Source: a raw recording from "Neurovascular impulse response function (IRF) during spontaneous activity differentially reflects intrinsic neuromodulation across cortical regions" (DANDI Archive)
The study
The authors use widefield imaging of dorsal cortex in awake, head-fixed mice to test whether the coupling between spontaneous neuronal activity and haemodynamics depends on neuromodulation (norepinephrine or acetylcholine).

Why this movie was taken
It is one of many resting-state recordings, not chosen for its content; no stimulus or drug is reported for it. Female Thy1-jRGECO1a mouse Thy1_301, implanted cannula, window over one hemisphere, anterior up (the picture may be rotated or mirrored). Same field in three panels: left, population neuronal calcium (jRGECO1a); middle, norepinephrine (GRAB-NE); right, total haemoglobin (blood volume, from reflectance). Grey shows change from each pixel's clip median, brighter is more; black outside is unexposed cortex. Ranges: calcium -4.6 to +6.1% dF/F, GRAB -3.3 to +3.8% dF/F, haemoglobin -3.2 to +2.3 µM. The clip covers 0-54 s in 181 frames, 0.3 s apart; in the middle and right panels every other frame is interpolated. Single cells are not resolved; smoothed; motion and bleaching not corrected; vessel artefacts can remain despite haemoglobin correction. No spatial scale. Recorded alongside (2 s means): pupil 24-25% of eye diameter in the first 4 s, 17% in the last bin (recording median 20); body movement highest at 0-2, 18-20 and 32-34 s.

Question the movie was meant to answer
How do spontaneous calcium, norepinephrine and blood volume vary over space and time, and how do they relate to each other and to arousal?

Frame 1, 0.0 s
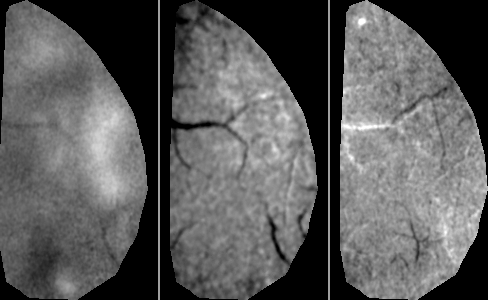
Excitatory neurons across a lateral band of this mouse's dorsal cortex are more active than their clip median, while a posterior, more medial territory is below it. From its position the band is probably somatosensory cortex, and the movement recorded at 0-2 s could be feeding it. Smaller active patches lie frontally and at the posterior edge. jRGECO1a pools calcium from many cell bodies and their neuropil, so this pattern shows regional populations firing separately rather than one global state.

Known from other work, locus coeruleus axons release norepinephrine widely during arousal, changing neuronal excitability and, through adrenergic receptors, constricting vessels. Local activity normally dilates arterioles, so blood volume rises about a second later. The recording asks how these opposing influences combine without a stimulus.

Pupil size is above the recording median, suggesting moderate arousal. Yet GRAB-NE in the tissue is near its median, only slightly raised anterolaterally, and haemoglobin shows no counterpart to the lateral calcium band, as expected if blood has not yet responded, though one frame cannot establish a lag. Surface vessels stand out instead: the large medial trunk has high haemoglobin and low GRAB-NE, so its dark GRAB-NE line probably reflects residual blood absorption rather than low norepinephrine.

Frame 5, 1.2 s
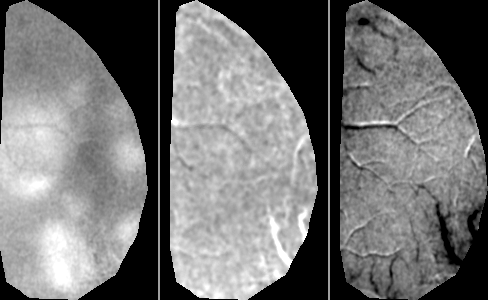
Activity passes from lateral to posterior and medial cortex within a second. The lateral population strengthens to 0.3 s, then falls below its median by 0.6 s, as probable visual cortex starts to rise; by 1.2 s that region and a medial territory, perhaps retrosplenial or hindlimb, are strongly active. The lateral band fades in place while the others grow separately, so this looks more like sequential recruitment of areas than one wave sweeping across tissue.

GRAB-NE rises across nearly all tissue between the 0.6 and 1.2 s samples, far more evenly than calcium. This fits widespread locus coeruleus release with the recorded movement, though brain motion or incomplete blood correction could contribute. Posterolateral vessels turn high in GRAB-NE as their haemoglobin falls, supporting residual absorption, while paired light and dark edges along the medial trunk's haemoglobin suggest it also shifted. Parenchymal haemoglobin still shows no clear rise over the earlier lateral band.

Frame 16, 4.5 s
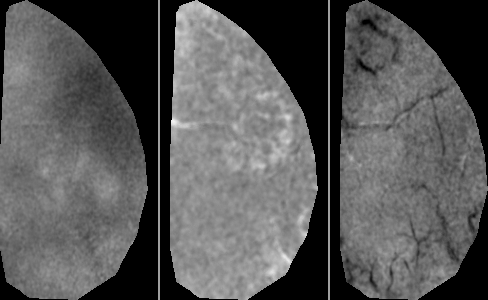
The medial and posterior populations peak together near 1.8 s, the medial one holding to 2.1 s, when calcium is raised across much of the cortex, then quiet within about a second. Smaller, separate events follow: a frontal-central patch, possibly forelimb or motor cortex, at 3.3 s, a visual burst at 3.6 s, anterolateral and posterior patches at 3.9 s and a central patch at 4.2 s. By 4.5 s anterolateral neurons are below their median.

GRAB-NE was highest at 1.2 s, dips by 2.4 s, recovers at 3.0-3.6 s and drops by 4.2 s, so it does not simply decay like one pulse of norepinephrine being cleared. It stays above its median throughout, which fits raised norepinephrine after movement, but rebounds within 0.6 s probably contain residual absorption or motion. Two rounded, mesh-like anterolateral territories stand out at 3.0-3.3 s without matching calcium. Locally strong sensor expression or residual blood signal could explain them as well as local release.

Medial parenchymal haemoglobin now rises, clearest at 2.4 s, roughly a second after those neurons became strongly active, as expected if arterioles dilate locally. It then fades, while the medial trunk and its branches lose haemoglobin by 4.5 s; noradrenergic constriction is possible, but vessel motion could contribute.

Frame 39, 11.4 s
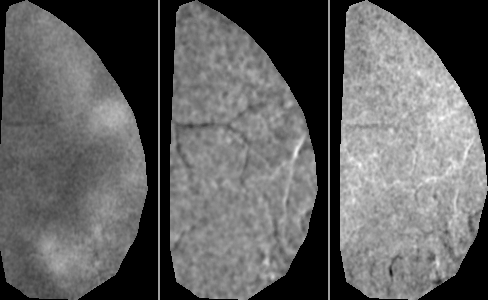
Excitatory populations keep taking turns while blood volume swings across most of the cortex. The lateral to anterolateral population, probably somatosensory, bursts at 6.3 and 6.9 s while posterior, likely visual, neurons are below their median. By 7.5 s it has quieted and activity appears posteriorly. Visual, medial and frontal-central neurons rise together at 8.7 s, the medial focus lasting to 9.0 s. Lateral neurons fire again at 9.9 and 10.5 s, either side of a central burst at 10.2 s, and anterolateral activity returns weakly by 11.4 s.

Local neurovascular coupling shows first: at 7.2 s, about 0.9 s after the first lateral burst, haemoglobin is raised over that tissue (about +0.5 µM) while medial cortex is 1 µM low, probably local arteriolar dilation. By 7.8 s the rise covers nearly all cortex, so a shared vascular drive or motion is added. It falls by 8.4 s and partly recovers at 11.4 s, with no clear local rise following the medial activity.

GRAB-NE is high as haemoglobin is low at 9.0 and 10.8 s, but both are low at 8.4 and 10.2 s, so the opposition is not consistent across parenchyma. Noradrenergic constriction could contribute, yet many vessels invert between the two signals, which points to residual blood absorption. The mesh-like territories recur in place, favouring fixed expression or vascular structure over local release.

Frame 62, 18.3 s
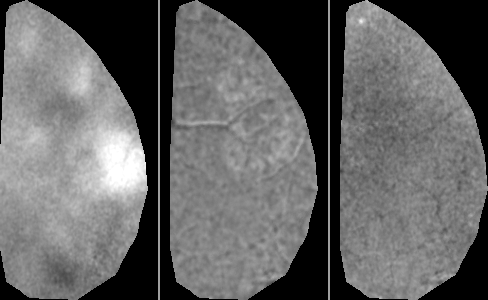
The somatosensory network dominates this interval, firing in repeated bursts rather than staying active. At 12.6 s probable lateral somatosensory neurons fire with a narrow medial strip, perhaps limb or trunk cortex. At 13.2 s calcium falls below its median nearly everywhere, deepest in lateral and visual cortex, a brief near-global quiet state; lateral neurons are the first to fire again, at 13.5 s, while visual cortex is still quiet. By 13.8 s they are below their median and medial and posterior areas are raised. The lateral area and strip fire together again, far more strongly, at 15.0 s, suggesting a fixed connected network. After a lull, a strong burst appears at the lateral edge at 18.3 s, within the recorded movement bout, so sensory feedback could contribute.

Blood volume drops widely by 12.6 s and surface vessels drop further at 13.8 s, but at 13.2 s the tissue of the first burst is spared by about 0.5 µM. After the stronger burst haemoglobin rises at 15.9 s, most over the same anterolateral tissue, which supports local dilation added to widespread vascular swings.

GRAB-NE is raised at 12.6 s as haemoglobin falls, allowing noradrenergic constriction, but bright vessels at 13.8 s mirror dark haemoglobin. The mesh is clear at 12.6 s yet not at 15.0 s, arguing against calcium crosstalk.

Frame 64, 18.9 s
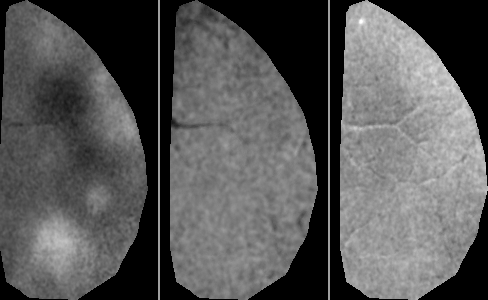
The lateral burst ends within 0.3 s as posterior, probably visual, neurons take over. Part of their territory was below its median at 18.3 s, is raised by 18.6 s and stays active at 18.9 s, joined by a small patch between it and the lateral area. Frontal-central neurons, perhaps motor or forelimb cortex, fall well below their median, so this is another handover between areas. Calcium also drops across most of the cortex in that same 0.3 s, fast enough that movement may contribute.

Haemoglobin rises almost everywhere by 18.9 s, with vessels standing out, and somewhat more over the lateral tissue that fired at 18.3 s. The extra lateral gain could be local dilation beginning, but the speed and breadth of the whole rise suit a shared vascular drive or brain motion better.

The GRAB-NE mesh strengthens at 18.6 s, then vanishes as haemoglobin rises, and the medial trunk turns dark, faintly even in calcium. That favours residual blood absorption or motion over a sudden loss of norepinephrine, although interpolation leaves the exact order uncertain.

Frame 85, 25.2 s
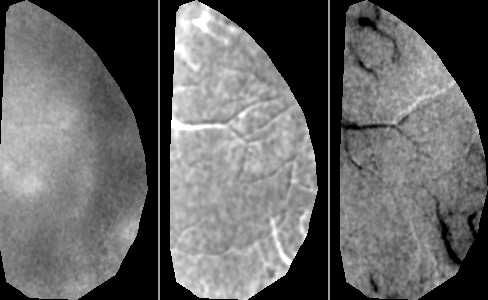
Excitatory populations keep handing over within about a second, now with larger swings. Frontal-central neurons rebound by 19.8 s, then anterolateral and posterior areas rise by 21.0 s. Posterior, likely visual, neurons fall deeply below their median from 21.6 to 22.2 s while the bordering medial-central tissue is active, then reverse strongly by 23.1 s. A compact burst follows at 24.0 s in probable lateral somatosensory cortex. It is gone by 25.2 s, when activity is weaker and mostly medial.

Local neurovascular coupling recurs in a new place: from 22.8 to 23.1 s haemoglobin rises in a patch of finely branching vessels over the medial-central tissue active at 22.2 s, probably dilating arterioles. The stronger lateral burst is followed only by a weak relative gain, about 0.4 µM above the rest of the cortex at 25.2 s, so the size of a burst does not set the size of its blood response.

Instead, the medial trunk and posterolateral vessels lose haemoglobin as GRAB-NE rises across tissue. Noradrenergic constriction is possible, but bright GRAB-NE vessels mirroring dark ones again suggest residual absorption or motion.

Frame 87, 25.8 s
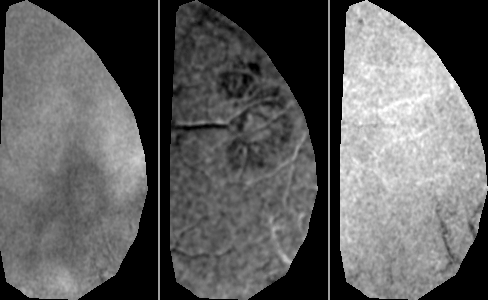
Two medial populations flare together and then fall silent within 0.6 s. The medial area already raised at 25.2 s intensifies at 25.5 s, joined by a strong frontal-central patch, perhaps forelimb or motor cortex. Both are near their median by 25.8 s, when lateral, probably somatosensory, neurons are raised alongside a small posterior patch, another handover between areas.

Blood volume meanwhile rises almost everywhere, and the medial trunk regains most of its lost haemoglobin. This is too widespread, and too soon after the local burst, to be its neurovascular response; a shared vascular drive or brain motion fits better.

GRAB-NE falls from high to low across the tissue. Norepinephrine may be dropping, but such a large fall in 0.6 s is probably faster than clearance and sensor unbinding alone would allow. The trunk flips from bright to dark with a contrasting edge, pointing to residual absorption and motion. The anterolateral mesh now falls below its surroundings, supporting a fixed structure that exaggerates global swings.

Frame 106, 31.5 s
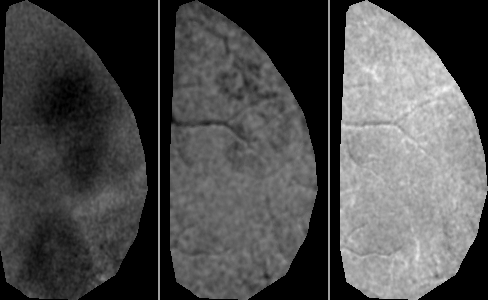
Neighbouring populations take turns, then excitatory activity falls across nearly the whole cortex. A curved anterolateral strip and a frontal patch fire at 27.6 s while posterior, probably visual, neurons are deeply quiet. The lateral, probably somatosensory, population bursts at 28.2 s, visual cortex at 29.1 s, and the lateral population again, more strongly, at 29.7 s; by 30.6 s it is below its median and the tissue along its medial border is active. At 31.5 s frontal-central and posterior neurons are quietest, with a weak band spared between them. This resembles a synchronised down state of quiet wakefulness. Raised haemoglobin could darken calcium generally, but shows no matching patches.

Blood volume falls sharply in surface vessels at 28.8 s, yet the lateral tissue that fired at 28.2 s keeps about 0.7 µM more than the rest, which suggests local dilation. It is widely high at 29.4 s, dips, and is high again at 31.5 s, without a clear local response to the stronger burst at 29.7 s, perhaps because those vessels had already dilated.

GRAB-NE brightens along the surface vessels at 28.8 s but little in parenchyma, favouring residual absorption over widespread release. At 31.5 s the medial trunk is dark in both signals, edged in haemoglobin, implicating motion too.

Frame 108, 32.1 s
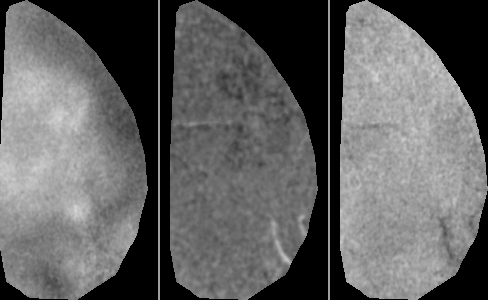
The excitatory network leaves its near-global quiet state within 0.6 s, and it does so in sequence. By 31.8 s neurons in a patch at the anterolateral edge and a curved strip medial to the lateral area are firing and most lateral, probably somatosensory, neurons are back near their median, while frontal-central and posterior, probably visual, populations stay silent and the posterior part of the lateral area drops. By 32.1 s the anterolateral patch is off, and frontal-central and medial neurons have rebounded together, with a small active focus persisting at the lateral area's medial border. This resembles a down-to-up transition, though after the quiet state at 13.2 s it was lateral neurons that fired first. Movement recorded in the 32-34 s bin could accompany it, but its onset is unresolved.

Haemoglobin remains high at 31.8 s as calcium recovers, so the earlier silence was probably mainly neuronal rather than absorption.

GRAB-NE shows no comparable tissue-wide surge, giving no clear sign that norepinephrine drove the rebound. Its medial trunk flips to bright and posterolateral vessels brighten as their haemoglobin darkens, again suggesting residual absorption or motion; interpolation blurs that timing.

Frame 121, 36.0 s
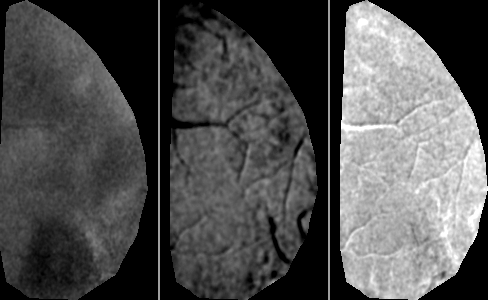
Excitatory populations keep changing partners through the recorded movement bin, then briefly synchronise before falling silent. A posterolateral area fires at 32.4 s and is still active at 32.7 s while posterior, probably visual, neurons are quiet. The largest event comes at 33.6 s, when frontal-central, central and medial populations, perhaps motor and limb cortex, fire together at about 3% while lateral and visual neurons stay low, as movement commands or sensory feedback could produce. Smaller patches then take turns until 35.4 s, when three separate medial, central and lateral patches, probably linked body-surface areas, burst together. By 36.0 s calcium is low nearly everywhere, deepest in visual cortex. Haemoglobin has no matching patch, so that focal silence is probably neuronal, although blood absorption may add to the general dimming.

GRAB-NE across parenchyma is modestly raised at 33.3-34.2 s, then falls well below its median by 35.4-36.0 s. Haemoglobin drops sharply at 33.6 s, rises by 34.2-34.8 s, falls at 35.4 s and rises again. Vessels mirror each other at 33.6 s, but at 34.2 s both signals are raised and at 35.4 s both are low, so the signals are not simple mirrors here. Movement-related norepinephrine release followed by clearance is plausible, though dark GRAB-NE vessels still indicate residual absorption. The repeated haemoglobin swings are too widespread and quick for local bursts alone; motion or shared vascular drive fits better.

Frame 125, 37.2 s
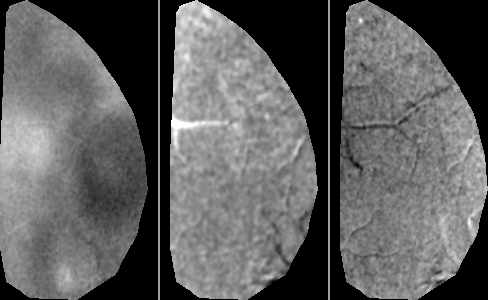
The excitatory network again leaves a near-global quiet state in steps, as it did at about 31.8 s. At 36.3 s an oblique frontal-central population fires while probable visual neurons fall to one of their deepest silences. By 36.6 s calcium is raised across most of the anterior cortex, with medial and lateral bursts and a posterior focus inside the formerly silent visual territory, while the tissue between stays low. The lateral, probably somatosensory, burst outlasts the medial one to 36.9 s. By 37.2 s lateral neurons are well below their median and medial neurons fire strongly, again suggesting alternating areas. Because lateral neurons led the recovery at 13.5 s, the site that fires first seems to differ between events, while visual cortex is late each time.

GRAB-NE is still low at 36.6 s and rises tissue-wide only by 37.2 s, so a norepinephrine surge does not visibly lead this rebound. Haemoglobin falls over that same step. Widespread release with constriction is possible, but the medial trunk turning bright in GRAB-NE as its haemoglobin darkens, while posterolateral vessels remain the reverse, favours residual absorption or motion. No local dilation has yet followed the bursts, though it may simply be too early.

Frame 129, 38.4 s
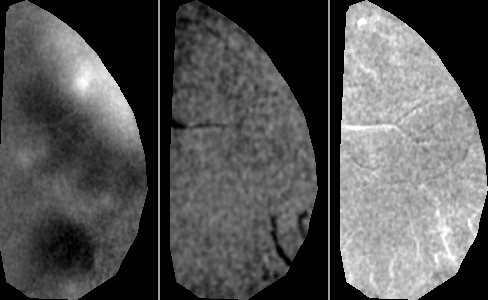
Excitatory activity passes through posterior cortex and ends in the anterolateral population. As the medial burst fades at 37.5 s, neurons along the anterior part of probable visual cortex fire. By 37.8 s only modest activity remains there, with a small lateral patch. An anterolateral focus ignites at 38.1 s and by 38.4 s spreads along the lateral edge, perhaps orofacial or barrel-related cortex, while visual neurons fall deeply silent and a frontal-central to lateral band quiets. Haemoglobin has no matching patches, so this contrast is probably neuronal.

Blood volume starts to recover by 37.8 s and is widely raised only at 38.4 s, about 1.8 s after the anterior rebound at 36.6 s. A neurovascular response could contribute, but the delay and breadth fit a shared drive or motion at least as well. Posterior vessels fill further by 38.4 s, possibly including dilation after the 37.5 s burst; the anterolateral burst is too recent to be the cause.

GRAB-NE drops tissue-wide by 37.8 s and stays low. Less norepinephrine could relax vessels, but dark GRAB-NE in blood-filled vessels keeps residual absorption likely.

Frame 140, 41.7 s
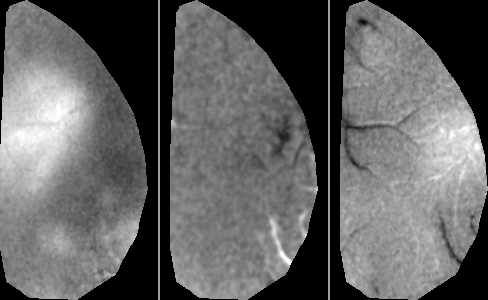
The lateral, probably somatosensory, population fires a sustained burst, and its own blood supply then responds. At 39.6 s only a narrow strip at its medial side is active while visual cortex is deeply silent, and at 39.9 s calcium falls below its median almost everywhere, another near-global quiet state. Lateral neurons are the first to leave it, firing at 40.2 s while other areas stay low, strengthening into a compact burst by 40.5 s and retreating to the lateral edge by 41.1 s. By 41.7 s the lateral area has fallen silent and a large frontal-central to medial population, perhaps motor and limb cortex, fires strongly, again an alternation between areas.

Haemoglobin is already raised medial to the lateral area at 39.6 s, just as the strip appears, so this early filling more likely follows activity there at 38.7 s. Over the lateral territory itself finely branching vessels fill between 40.8 and 41.7 s, about a second after its peak. The medial trunk meanwhile loses blood, so shared vascular drive cannot explain this patch. It is stronger evidence of local arteriolar dilation than the event at 23.1 s.

GRAB-NE stays about 1% below its median from 40.2 to 41.4 s even as haemoglobin falls, then climbs at the end as haemoglobin recovers, so neither step shows noradrenergic constriction. A dark branching GRAB-NE patch over the newly filled vessels shows that blood absorption remains uncorrected.

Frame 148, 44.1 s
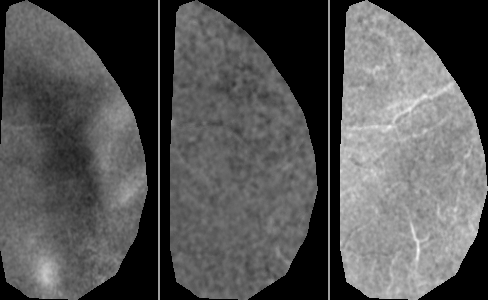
The frontal-central to medial population climaxes at 42.0 s, the strongest burst of this interval, and collapses by 42.6 s to a small medial remnant that lasts to 43.2 s. A frontolateral patch peaks at 43.2 s as lateral, probably somatosensory, neurons quiet. By 44.1 s the tissue that burst is well below its median, probably recurrent excitation giving way to a refractory down state. Lateral neurons are modestly raised again, and a compact focus fires within visual cortex that was deeply silent at 42.9 s.

Blood volume spreads from the lateral territory to nearly all cortex by 42.6 s, including the tissue just active. Local dilation may contribute, but the fall by 43.2 s and recovery by 44.1 s are widespread. The lateral filling has faded by 43.2 s, so that local response was brief.

GRAB-NE drops as haemoglobin rises, rebounds by 43.2 s and falls again. The anterolateral mesh turns very dark at 42.6 s, then disappears, too fast for norepinephrine clearance alone and further favouring residual blood absorption.

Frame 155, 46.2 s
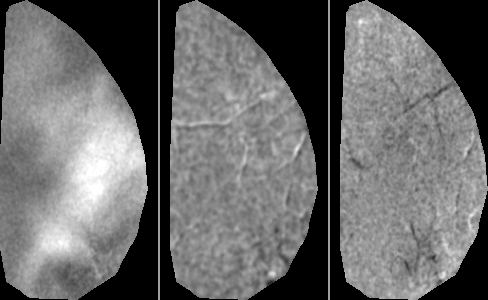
The lateral, probably somatosensory, population fires twice, with a deep silence between bursts. It peaks at 44.7 s and drops below its median by 45.0 s as frontal-central and medial neurons rise modestly. It remains quiet until 45.9 s, then fires more strongly by 46.2 s. Visual cortex reverses just as abruptly: the focus active at 44.1 s is silent by 44.4 s, and at 46.2 s its anterior part is active while its posterior part is low. This fits local populations alternating between active and down states, with silence probably allowing recovery from adaptation.

GRAB-NE runs low, high, low, higher at 44.4, 45.0, 45.6 and 46.2 s, opposite to haemoglobin. Such reversals are too fast for norepinephrine clearance; residual absorption is likelier, perhaps driven by undersampled pulse or breathing. Lateral-edge vessels brighten in both signals at 46.2 s, so motion probably contributes. The widespread haemoglobin rise at 45.6 s hides any local response to the first burst; the second is too recent to judge.

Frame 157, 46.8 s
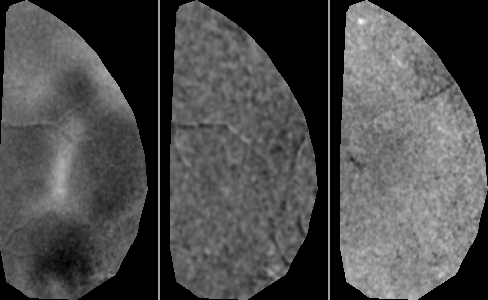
The lateral, probably somatosensory, burst contracts and then collapses, leaving only its medial border firing. At 46.5 s its neurons remain intense in a rounded territory while the anterior visual population drops out and a frontal-medial patch is modestly raised. By 46.8 s most lateral neurons are below their median. The surviving narrow strip was already active within the burst, so it outlasts its neighbours rather than igniting anew, perhaps because a separate body-surface area leaves the active state later. Activity also lingered along this border at 30.6 and 32.1 s. Visual cortex is now deeply silent without a matching haemoglobin patch, so this is probably a neuronal down state.

Blood volume has not yet risen across the cortex: haemoglobin stays about 0.2 µM below its median at 46.8 s. The recently active lateral tissue gains about 0.2 µM and dark posterior vessels largely refill, so local dilation may be starting, but the change is too small to separate from vessel shifts. GRAB-NE falls tissue-wide by more than 1% with little change in parenchymal blood, so this fall is not a simple mirror. Its medial trunk flips dark, faintly in calcium too, implicating motion or residual absorption at least as much as norepinephrine clearance.

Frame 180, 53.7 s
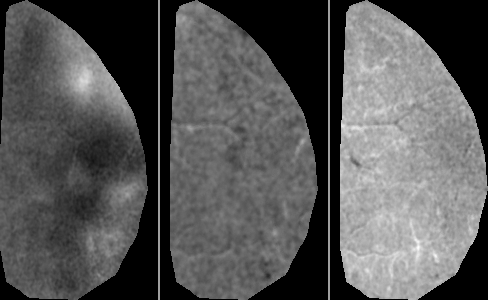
Blood fills the lateral, probably somatosensory, territory after the 46.2-46.5 s burst. Finely branching vessels begin to fill there by 47.4 s, about a second after it, and are clear by 48.0 s, when central-lateral neurons are firing again; the filling spreads through vessels across most of the cortex by 49.2 s. Local arteriolar dilation probably starts it, with a broader drive added.

Frontal-central neurons swing widely. They are deeply quiet at 47.7 s, fire strongly with medial neurons at 48.3 s, and fall again. From 50.4 to 52.2 s calcium is low across most of the cortex, broken only by local bursts, the longest quiet spell so far; frontal-central neurons are deepest at 51.3 s. Blood volume dips there from 51.0 s, about 0.9 µM below the rest and slightly more medially. Less blood would brighten calcium, so this down state is neuronal, and reduced local demand may explain the dip. Medial-central neurons recover by 52.5 s, visual neurons burst at 53.1 s, and at 53.7 s an anterolateral focus fires while lateral neurons fall silent.

GRAB-NE rises by 50.4 s, then drops tissue-wide by 51.0 s without a widespread haemoglobin rise, so simple mirroring fails here. It partly recovers by 52.5 s, so that drop is brief. It rides on a slow decline, however: GRAB-NE now averages about 1.4% below its first 10 s. Slowly falling norepinephrine would suit the constricted pupil (17%, from 24-25%), though bleaching could add to it.

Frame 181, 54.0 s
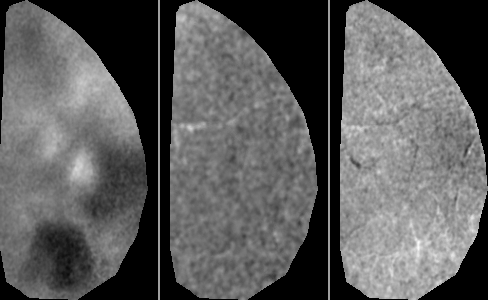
Excitatory activity leaves the anterolateral population and appears in two compact central populations within 0.3 s, as visual cortex falls silent. The anterolateral focus weakens and becomes diffuse. The stronger new burst lies at the medial border of the lateral, probably somatosensory, area, with a weaker one anteromedial to it. That border outlasted a lateral burst at 46.8 s, but here it ignites while lateral neurons stay quiet, which supports a separate population, perhaps another body-surface area. Posterolateral neurons, raised at 53.7 s, are now below their median.

Visual cortex drops sharply with no matching new rise in haemoglobin, so this is probably another abrupt neuronal down state. Haemoglobin falls slightly, mostly laterally and in lateral vessels, so reduced absorption could contribute to the broader calcium rise but not to the compact bursts. Any blood response to those bursts would come after the clip ends.

GRAB-NE rises only slightly, mainly along the medial trunk, giving no clear sign that norepinephrine drove this handover.

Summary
Excitatory neurons in this awake cortex fire as regional populations that hand activity over within about a second, probably by recurrent excitation, adaptation and long-range connections. Lateral, probably somatosensory, neurons gave way to visual and medial areas by 1.2 s. A broad frontal-central to medial burst accompanied the third movement bout at 33.6 s, and a stronger one at 42.0 s left the same tissue silent by 44.1 s. Calcium fell nearly everywhere at 13.2, 31.5, 36.0 and 39.9 s, and for most of 50.4-52.2 s.

Blood volume mostly swung across the whole cortex, but beneath those swings blood followed activity locally by about 0.9-1.2 s, probably through arteriolar dilation. Fine vessels filled over recently active tissue at 7.2, 23.1, 41.7 and 47.4-48.0 s, and frontal-central blood dipped after its neurons fell silent at 51 s. GRAB-NE changed far more evenly than calcium, as diffuse locus coeruleus projections would predict. It was highest in the first seconds and drifted down by about 1.3% over the clip while haemoglobin drifted up and the pupil narrowed.

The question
The movie answers this partly. Calcium is patchy and fast: about half its variance is shared across the cortex, against four fifths for GRAB-NE and two thirds for haemoglobin. With the shared signal removed, local calcium leads local haemoglobin by 0.9-1.2 s (r about 0.33; at most 0.10 when the signals are misaligned), and a second recording of this mouse agrees (0.36 at 0.9 s). Coupling varies: the 24.0 s burst had a weak response and the 29.7 s burst none.

For norepinephrine two timescales differ. Fast tissue-wide GRAB-NE jumps cannot be read as release: in this dataset a mutant sensor that cannot respond to norepinephrine jumps about two thirds as much (0.70 against 1.07% per 0.6 s), and here vessels and the anterolateral mesh invert with haemoglobin, which indicates residual absorption and motion. The slow opposition of GRAB-NE and haemoglobin is strong (r about -0.9) and would fit noradrenergic constriction easing as arousal falls. The sensor did not drift in the same mouse's recording with a steady pupil, but that was made later, so early bleaching is not excluded. GRAB-NE and pupil correlate (r 0.79) only through this shared decline (0.20 once it is removed). Movement-related swings are clearer in calcium, which follows whisking (r 0.66 after detrending), than in GRAB-NE (0.22). GRAB-NE did not visibly lead the rebounds at 31.8 or 36.6 s. No causal role for norepinephrine is shown.

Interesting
First, neurons along the lateral area's medial border outlast its burst at 46.8 s and fire while it is quiet at 30.6 and 54.0 s. They may represent another body surface. Confidence in the separate timing is fairly high, in identity low; sensory mapping in the same mouse would test it.

Second, probable visual cortex falls silent as a sharply bounded territory (13.2, 22.2, 36.3, 54.0 s) without matching haemoglobin. Averaged over 19 such silences, its blood volume dips by about 0.2 µM some 0.9-1.2 s later, as expected if neuronal activity really fell. This could be a local down state in an awake animal. Confidence that it is neuronal is moderate; laminar recordings should show loss of spiking there, and would separate withdrawn thalamic drive from local inhibition.

Third, near-global quiet states end in regional steps, but not from one fixed site: lateral neurons fired first at 13.5 and 40.2 s, an anterolateral patch and a strip medial to the lateral area at 31.8 s, and frontal-central neurons at 36.3 s. Visual cortex was still low at the first step of all four. Recovery may start wherever excitability returns soonest, with visual cortex, perhaps lacking input, waking late. Four events give low to moderate confidence; aligning many quiet states across recordings, with and without visual stimulation, would test it.

